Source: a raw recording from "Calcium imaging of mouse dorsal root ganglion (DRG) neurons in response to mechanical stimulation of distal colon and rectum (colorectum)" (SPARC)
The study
The authors keep mouse colorectum, spinal nerves and T12 to S1 dorsal root ganglia (DRG) connected ex vivo in warm Krebs solution, stimulate the colorectum mechanically and then chemically, and image the ganglia to find which sensory neurons respond and where they lie.

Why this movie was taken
It is one of many recordings across ganglia, animals and stimuli, not chosen for its content. It films the T13 DRG of a female mouse, 21.7 weeks, zymosan group (treatment not described). VGLUT2 sensory neurons express the calcium indicator GCaMP6f (brighter when calcium rises); only a small share of a ganglion's neurons serve the colon. The file name suggests graded distension, 15 to 60 mmHg, but this is not certain; onset times are not recorded. Top: widefield fluorescence, reduced in size. Bottom: same field, aligned and lightly smoothed, showing each spot's rise over baseline relative to its surroundings (black none, white 4%); whole-field changes are hidden, and movement, focus shifts or debris can light it up. 175 frames, 0 to 34.8 s, one in 12 kept, so brief events can be missed. Scale unknown; the record's frame rate does not fit this file.

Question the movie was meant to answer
Do any neurons in this ganglion change their calcium signal during the probable distension, and if so, where and when?

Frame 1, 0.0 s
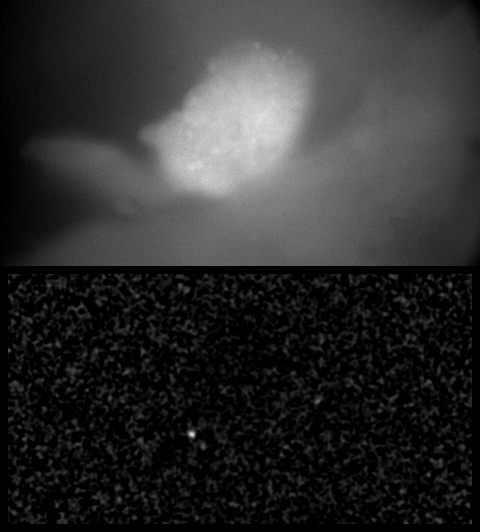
The T13 ganglion is a package of sensory cell bodies lying between spinal nerve and spinal cord. Each neuron sends one branch toward the periphery and one into the cord, and here the VGLUT2 neurons, which include most nociceptors, carry GCaMP6f. The ganglion therefore glows as a compact oval with single somata faintly resolved, while the strand joining one end, probably nerve or root, is much dimmer.

When the colorectal wall stretches, mechanosensitive endings depolarize and fire. Spikes that invade the soma open voltage-gated calcium channels, and GCaMP6f brightens. Distension, if that is the stimulus, asks which few of these neurons serve the colon and at what pressure they are recruited. Zymosan might have sensitized them, but one recording cannot show that.

Most of the ganglion is quiet relative to baseline. One soma-sized spot, within a cluster of bright cell bodies near the strand end, is already well above its baseline, with a weaker neighbour beside it. That neuron probably has raised calcium at the start, from ongoing firing or an earlier event, so it cannot yet be tied to distension. A faint spot at the opposite margin could be edge movement. Later frames must show whether the signal decays or recurs.

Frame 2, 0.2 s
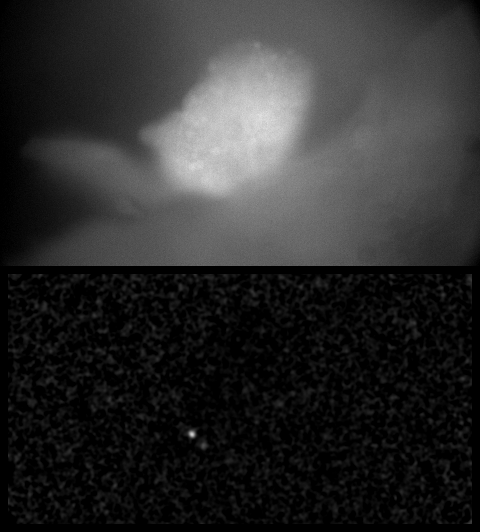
The same neuron still holds raised calcium, and the rest of the ganglion stays quiet. Its soma remains at about the same level above baseline as before, so the signal is not single-frame noise. The weaker neighbour also persists in the same place, standing out a little better now that the background flicker is lower, so it is probably a second soma with a smaller rise, although light scattered from nearby tissue could contribute.

A steady level could mean continued firing that keeps calcium entering as fast as pumps and exchangers remove it, or slow clearance after an earlier burst. The true interval is uncertain, so this pair of frames cannot separate the two. Neither cell shows an onset here that could be matched to distension.

The faint spot at the opposite margin has gone, which favours noise or edge movement over a sustained neuronal response.

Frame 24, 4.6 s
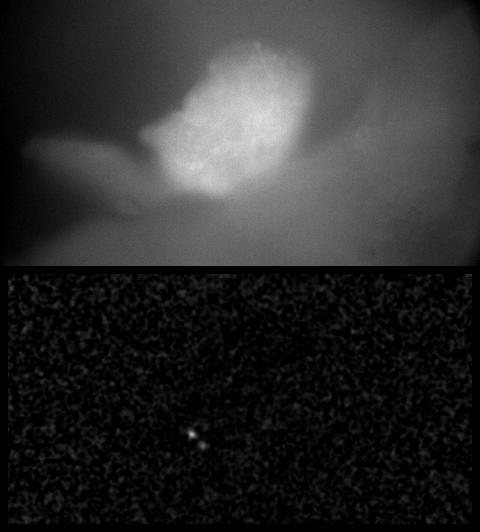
The brighter neuron's calcium fell and then rose again, so its activity comes in episodes and is neither a steady plateau nor the tail of one earlier burst. Its GCaMP6f signal sinks gradually from 2.8% at the start to about 0.7% at 2.4 s, still above background, then after a small hesitation near 3.2 s climbs through 3.8 s to 2.3% at 4.6 s. A fall and a recovery that each take about two seconds probably follow slowly changing firing rates, with pumps and exchangers clearing calcium whenever spikes thin out.

The neighbour follows its own course: it doubles from about 1% to 2% between 2.2 and 3.2 s, while the first cell is near its lowest. That makes scattered light from the first cell an unlikely source and supports two separate somata. The ganglion does not measurably move or change sharpness here, so a shift trading brightness between adjacent spots is also unlikely.

These are the first rises seen, but with no stimulus timing they could be spontaneous firing as easily as distension. No other neuron visibly joins, which argues against broad recruitment so far.

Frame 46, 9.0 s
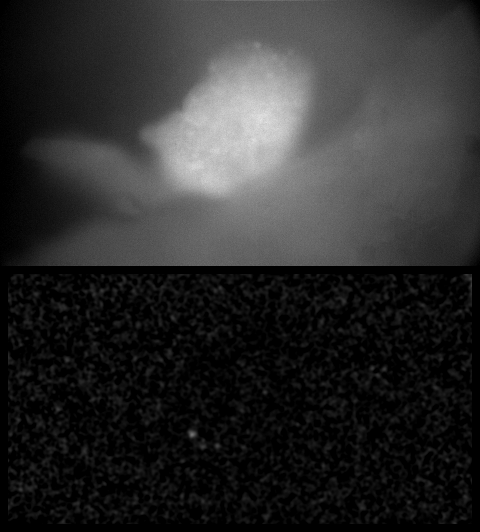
A third neuron joins the active pair: its calcium jumps between 7.0 and 7.6 s in a soma-sized spot just beyond the weaker neighbour, falls by about half by 8.2 s, rises a little again near 8.8 s and is fading at 9.0 s. A sudden rise with a second small step on its decline fits a short burst followed by a few more spikes, with calcium clearance and GCaMP6f unbinding in between. The ganglion neither moves nor changes sharpness, so tissue movement is an unlikely source.

The first neuron holds its highest signal from about 5.2 to 7.6 s, then declines, losing about half over some 1.5 s. That is slower than the third cell's first drop and probably means its firing tapers off, unless the two somata clear calcium at different rates. The neighbour really does sink towards background around 7.6 to 8.4 s, in the raw fluorescence too, and is recovering by 9.0 s.

The three cells follow different time courses, which suggests separate drive. Colonic afferents recruited at different pressures could look like this, but so could spontaneous firing. The rest of the ganglion shows no clear response.

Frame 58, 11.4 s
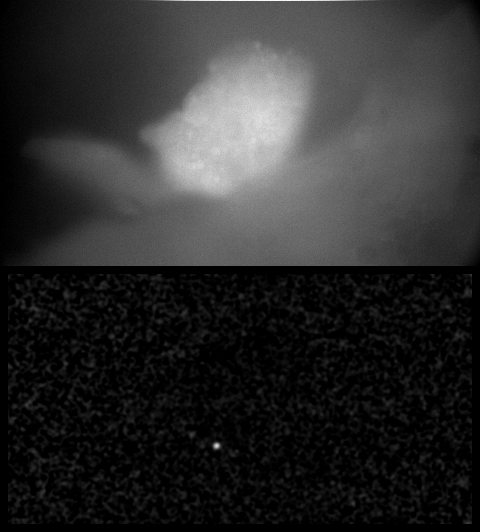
The third neuron fires again, and more strongly: its calcium is near background at 10.6 s, stands out by 11.0 s and reaches about 2.7% at 11.4 s, against 1.7% at its earlier peak. A second, larger rise in the same soma makes a chance flicker unlikely and suggests a longer or faster spike burst, with calcium entering faster than it is cleared. The ganglion stays still and equally sharp during this rise and other bright cells do not light up with it, so focus is an unlikely contributor.

Its two companions move the other way. The first neuron declines to a faint remnant, while the neighbour recovers to a modest peak near 10.2 s, then fades almost to background. This exchange supports independent drive to the three cells. Sequential recruitment by rising colonic pressure remains possible, but unsynchronized spontaneous bursting fits equally well, and no wider group of neurons joins.

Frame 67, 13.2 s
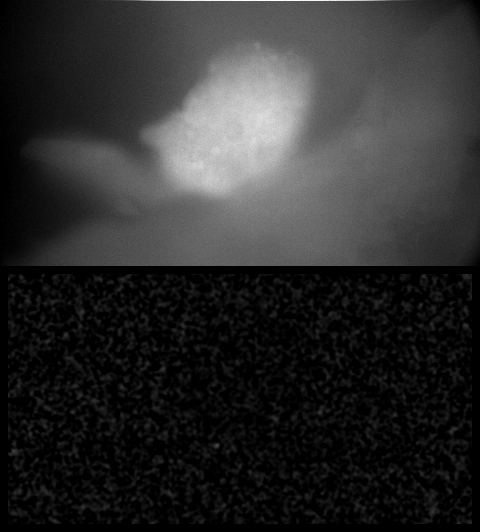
The third neuron's burst ends and its calcium is cleared, though not in one step. Its soma stays near peak through 11.6 s, loses more than half its signal by 12.2 s, rises slightly again at 12.4 to 12.6 s, and then fades to a faint level at 13.2 s. The early drop probably means spike-driven calcium entry has slowed or stopped, so that pumps, exchangers and mitochondria win. The small rebound makes a few late spikes a better account of the tail than residual calcium simply leaving a large cell body. The ganglion keeps its position and its sharpness stays within its usual scatter, so the fall is a real loss of GCaMP6f signal.

The first neuron's remnant sinks into the background flicker by about 12.8 s and the neighbour does not recover, leaving the active cluster almost silent for the first time. No other soma takes over. Colonic afferents could fall quiet as pressure drops or as they adapt to a held stretch, but a gap between spontaneous bursts would look the same.

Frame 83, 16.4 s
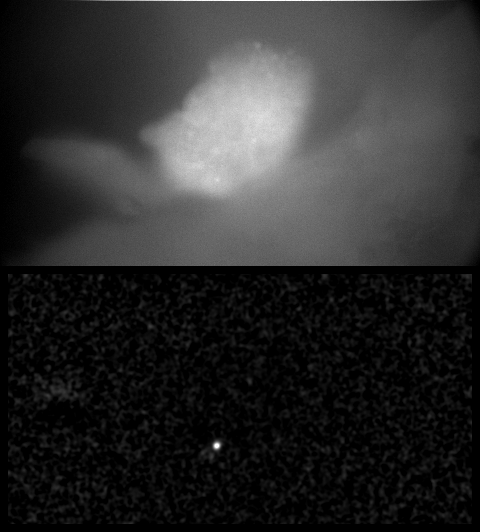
The third neuron fires its strongest burst so far, ending the cluster's brief silence. Its soma is near background at 14.0 s, holds a weak rise of about 1% from 14.4 to 15.0 s, then climbs steeply through 15.4 s and touches the display's 4% ceiling from 16.0 s. The steep climb probably reflects repeated spikes adding calcium faster than it is cleared. The cell now stands out even in the raw fluorescence, and the ganglion neither moves nor sharpens, so focus is an unlikely cause.

A haze wider than one soma appears first, from about 14.0 s, as two diffuse patches beside the cell. Both reach about 1% in the raw fluorescence near 15 s; one has gone by about 16.2 s, while the other persists, weaker, at 16.4 s. Their separate time courses suggest at least one deeper neuron firing out of focus, so the third neuron is probably not alone, although no soma is resolved there. The late haze with a dark band along the strand is probably local tissue movement.

Three bursts of growing size in one neuron fit stepped colonic pressure, but also irregular spontaneous firing. Its two earlier companions show no distinct recovery.

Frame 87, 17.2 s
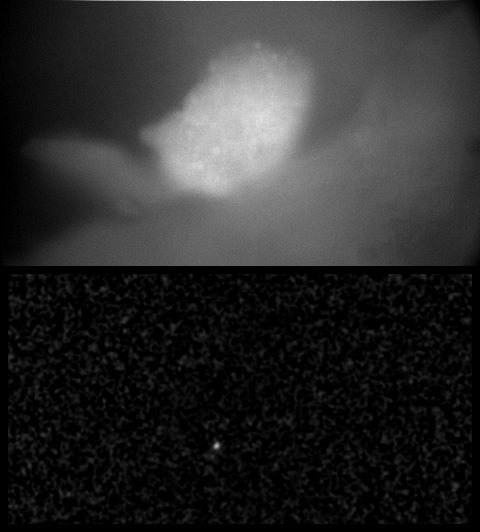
The third neuron's strongest burst is ending, and calcium clearance now outpaces entry. Its soma sits at the display ceiling through about 16.8 s, but the raw fluorescence shows the peak near 16.6 s, about 5% above its level in quiet periods, against roughly 3.6% and 2.2% in its two earlier bursts. It then drops at 17.0 s and again by 17.2 s to a moderate level still well above background. As after the previous burst, the drop probably follows slower or halted firing, with extrusion, mitochondrial uptake and GCaMP6f unbinding setting the pace.

The haze along the strand fades almost completely by 16.8 s while the neuron is still at ceiling, and the ganglion itself has not moved. Movement of the strand is therefore not the source of the neuron's signal or of its fall.

The remaining diffuse patch beside the soma fades more slowly and is still faintly present at 17.2 s, as expected if a deeper neuron is also falling quiet; light scattered from the bright soma could add to it. Only one soma is clearly resolved, and neither release of colonic pressure nor spontaneous burst ending can be excluded.

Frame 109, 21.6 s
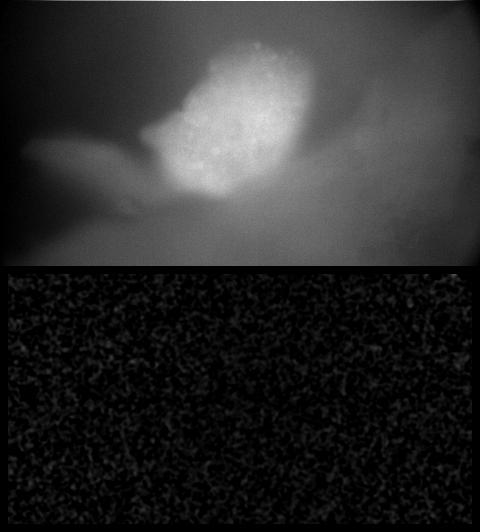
The whole active cluster falls silent and stays that way, the longest quiet stretch so far. The third neuron goes from a moderate signal at 17.2 s to a faint one at 18.0 s and to background by about 18.6 s; the diffuse patch beside it fades over the same second. None of the three cells stands out again through 21.6 s. The ganglion stays in place with its somata still resolved, so a lost view is an unlikely reason.

The signal halves about every 0.6 s on this clock, in one smooth decline. After the smaller burst before it, the first drop was about as fast but a small rebound prolonged the tail. That earlier tail was therefore probably a few late spikes and not slow calcium removal, and here firing probably stopped more cleanly.

Three neurons quiet together could mean that colonic pressure was released, or that the endings adapted, though the first two had already faded some seconds before the third. Independent spontaneous bursters can also pause together by chance, and very brief events could fall between frames. No other neuron responds, so nothing suggests a delayed, wider recruitment.

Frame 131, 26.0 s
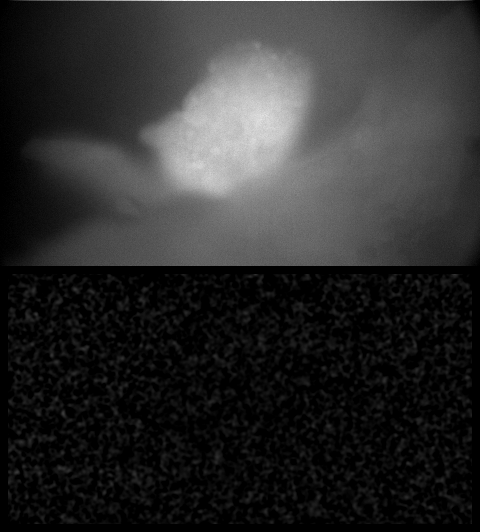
The ganglion stays silent: none of the three neurons rises above the background flicker through 26.0 s, and no other soma takes over. The ganglion holds its position and its somata remain as well resolved as before, so a response as large as the earlier bursts should have been visible unless it fell between frames.

The quiet has now lasted over 7 s, while the third neuron's earlier bursts were separated by only about 2 s or less, so this is more than another gap of the same kind. It is not a simultaneous stop, however: the first two neurons faded at about 12 to 13 s, some 5 s before the third, so the cells dropped out one after another. That order argues against all three losing one shared drive at a single moment. Different pressure thresholds, different rates of adaptation to a held stretch, or separate spontaneous bouts that ended in turn would all produce it, and without a pressure record the frames cannot decide between these.

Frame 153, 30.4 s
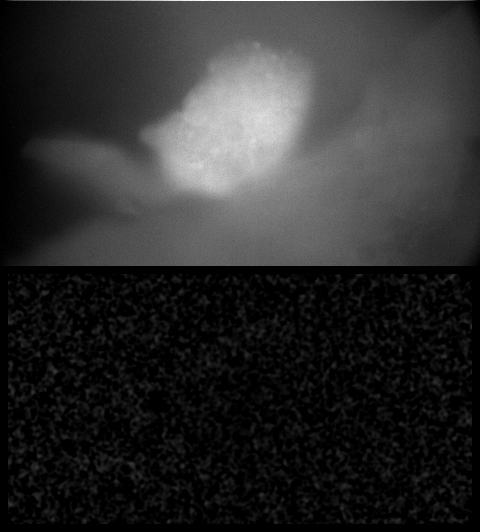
The three neurons remain silent, and no other soma shows a calcium rise above the background flicker through 30.4 s. The somata are still resolved in the raw fluorescence, so a burst as large as the earlier ones should have been detectable. Sparse spikes, or a burst falling between frames, could still be missed.

The third neuron has now been quiet for about 12 s, so the gaps of about 2 s between its earlier bursts no longer describe its behaviour. If these are colonic afferents, silence does not by itself mean that pressure was released. Colonic cells in a thoracolumbar ganglion send their fibres through the splanchnic nerve, where muscular afferents adapt faster to held distension than their pelvic counterparts, and mesenteric afferents, often rapidly adapting, are common (PMC6288476). Adaptation, pressure release and the end of a spontaneous bout therefore all remain open, and the cells' colonic identity is unproven.

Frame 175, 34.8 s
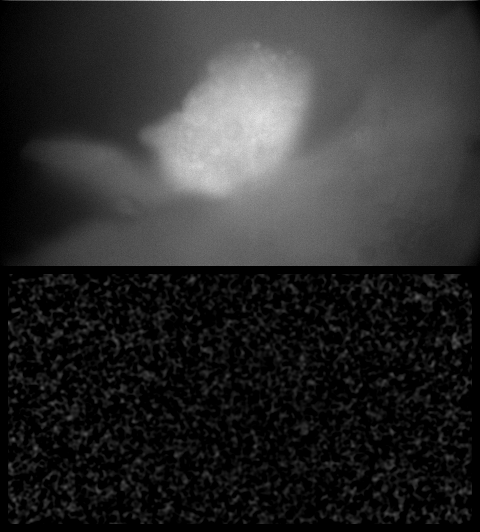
The third neuron ends the long silence: its soma rises weakly to about 0.9% near 31.0 s, then more clearly to 1.8% at 33.6 s, and is back near background by 34.2 s. Both rises sit at the same place as its earlier bursts, and the second is as large as its first burst of the recording, so it probably reflects a short run of spikes followed by quick clearance. Its two former companions stay silent.

A soma near the opposite pole also becomes active. Its calcium rises from 32.4 s to about 1.6% at 32.6 s, decays by 33.2 s, and rises again, more weakly, at 34.2 to 34.4 s. The same spot brightens repeatedly in another recording of this ganglion, under mucosal shear, so a neuron is far more likely than debris. A fainter patch at the ganglion's side from about 32.2 s is not confirmed in the raw fluorescence and could be edge movement. The last frame is noisier, so a faint remnant could be hidden.

The two cells fire at different times, which suggests separate drive. Low spontaneous firing would look like this, but so could a weak late response. Overall, three neurons near the strand end and one at the opposite pole changed calcium, mostly before 18 s, and without a pressure record their link to distension stays unproven.

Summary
The T13 ganglion houses sensory cell bodies that relay signals from peripheral endings to the spinal cord. Spikes invading a soma open calcium channels, and GCaMP6f in VGLUT2 neurons reports the rise. Activity here was sparse and mostly in three neighbouring neurons near the strand end. The first already had raised calcium at 0.0 s, fell to about a quarter of that by 2.4 s, recovered to its highest level at about 5.2 to 7.6 s and sank into background at 12 to 13 s. Its weaker neighbour peaked near 3.2 s and again near 10.2 s. The third neuron peaked at 7.6 s, 11.4 to 11.6 s and, most strongly, 16.6 s (about 2, 3.6 and 5% in the raw fluorescence), and was at background by about 18.6 s. Diffuse patches beside it at 14 to 17.5 s probably came from one or more deeper neurons. These rises probably reflect spike bursts, and the falls calcium clearance after firing slowed. The ganglion then stayed quiet until the third neuron rose again near 31.0 and 33.6 s and a soma near the opposite pole at 32.6 and 34.2 s. The ganglion barely moved, so focus and drift do not explain these signals.

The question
The movie answers the where and when, not the why. Calcium changed in three neurons near the strand end: the first (0.0 to about 12 s, with a dip at 2.4 s), its neighbour (0.0 to 7 s and 9 to 11 s) and the third (7.2 to 18 s, then 31.0 and 33.6 s). A fourth, near the opposite pole, very probably changed at 32.4 to 33.0 s and 34.2 to 34.4 s. A faint spot at the ganglion's side is doubtful. No wider recruitment of resolved somata is visible, and the mean raw fluorescence of the ganglion's centre stays level to within about half a percent. Whether distension caused any of this is not answered. Onset times are missing, the clock is uncertain, and the first neuron was active from the start. In another probable distension recording of this ganglion, a soma at the third neuron's position again fired mostly before 18 s, which fits a stimulus. But in one shear recording somata at the first and third neurons' positions also fired, already from its start, while in another shear recording both were silent. Their activity is therefore not specific to distension, and ongoing spontaneous firing is a serious alternative.

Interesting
1. Activity passed from the first neuron to the third. This could reflect different pressure thresholds or receptive fields, or unrelated spontaneous bouts. The order is secure, its cause is not. In earlier work with a similar preparation, pressure rose from 15 to 60 mmHg in 5 s steps (PMC6513768); with such steps synchronized to imaging, stretch-driven cells should repeat the order. Cutting the peripheral nerve should help expose activity arising in the ganglion.

2. The third neuron's first three bursts grew larger. Rising pressure, sensitization or irregular firing could explain this. The growth is sure, because it is also present in the unclipped raw fluorescence, but the smaller late bursts show that it did not last. Full-rate imaging with soma recording, under stepped and repeated constant pressures, could separate these.

3. The three most active neurons lie close together. They might share a target, or be coupled through satellite glia: colonic inflammation in mice increases gap-junction coupling among these glia in sensory ganglia (PMC4602093). Their staggered timing gives coupling little support, and three cells could cluster by chance; confidence is low. Retrograde colon tracing, spatial statistics across ganglia and gap-junction block would test this.

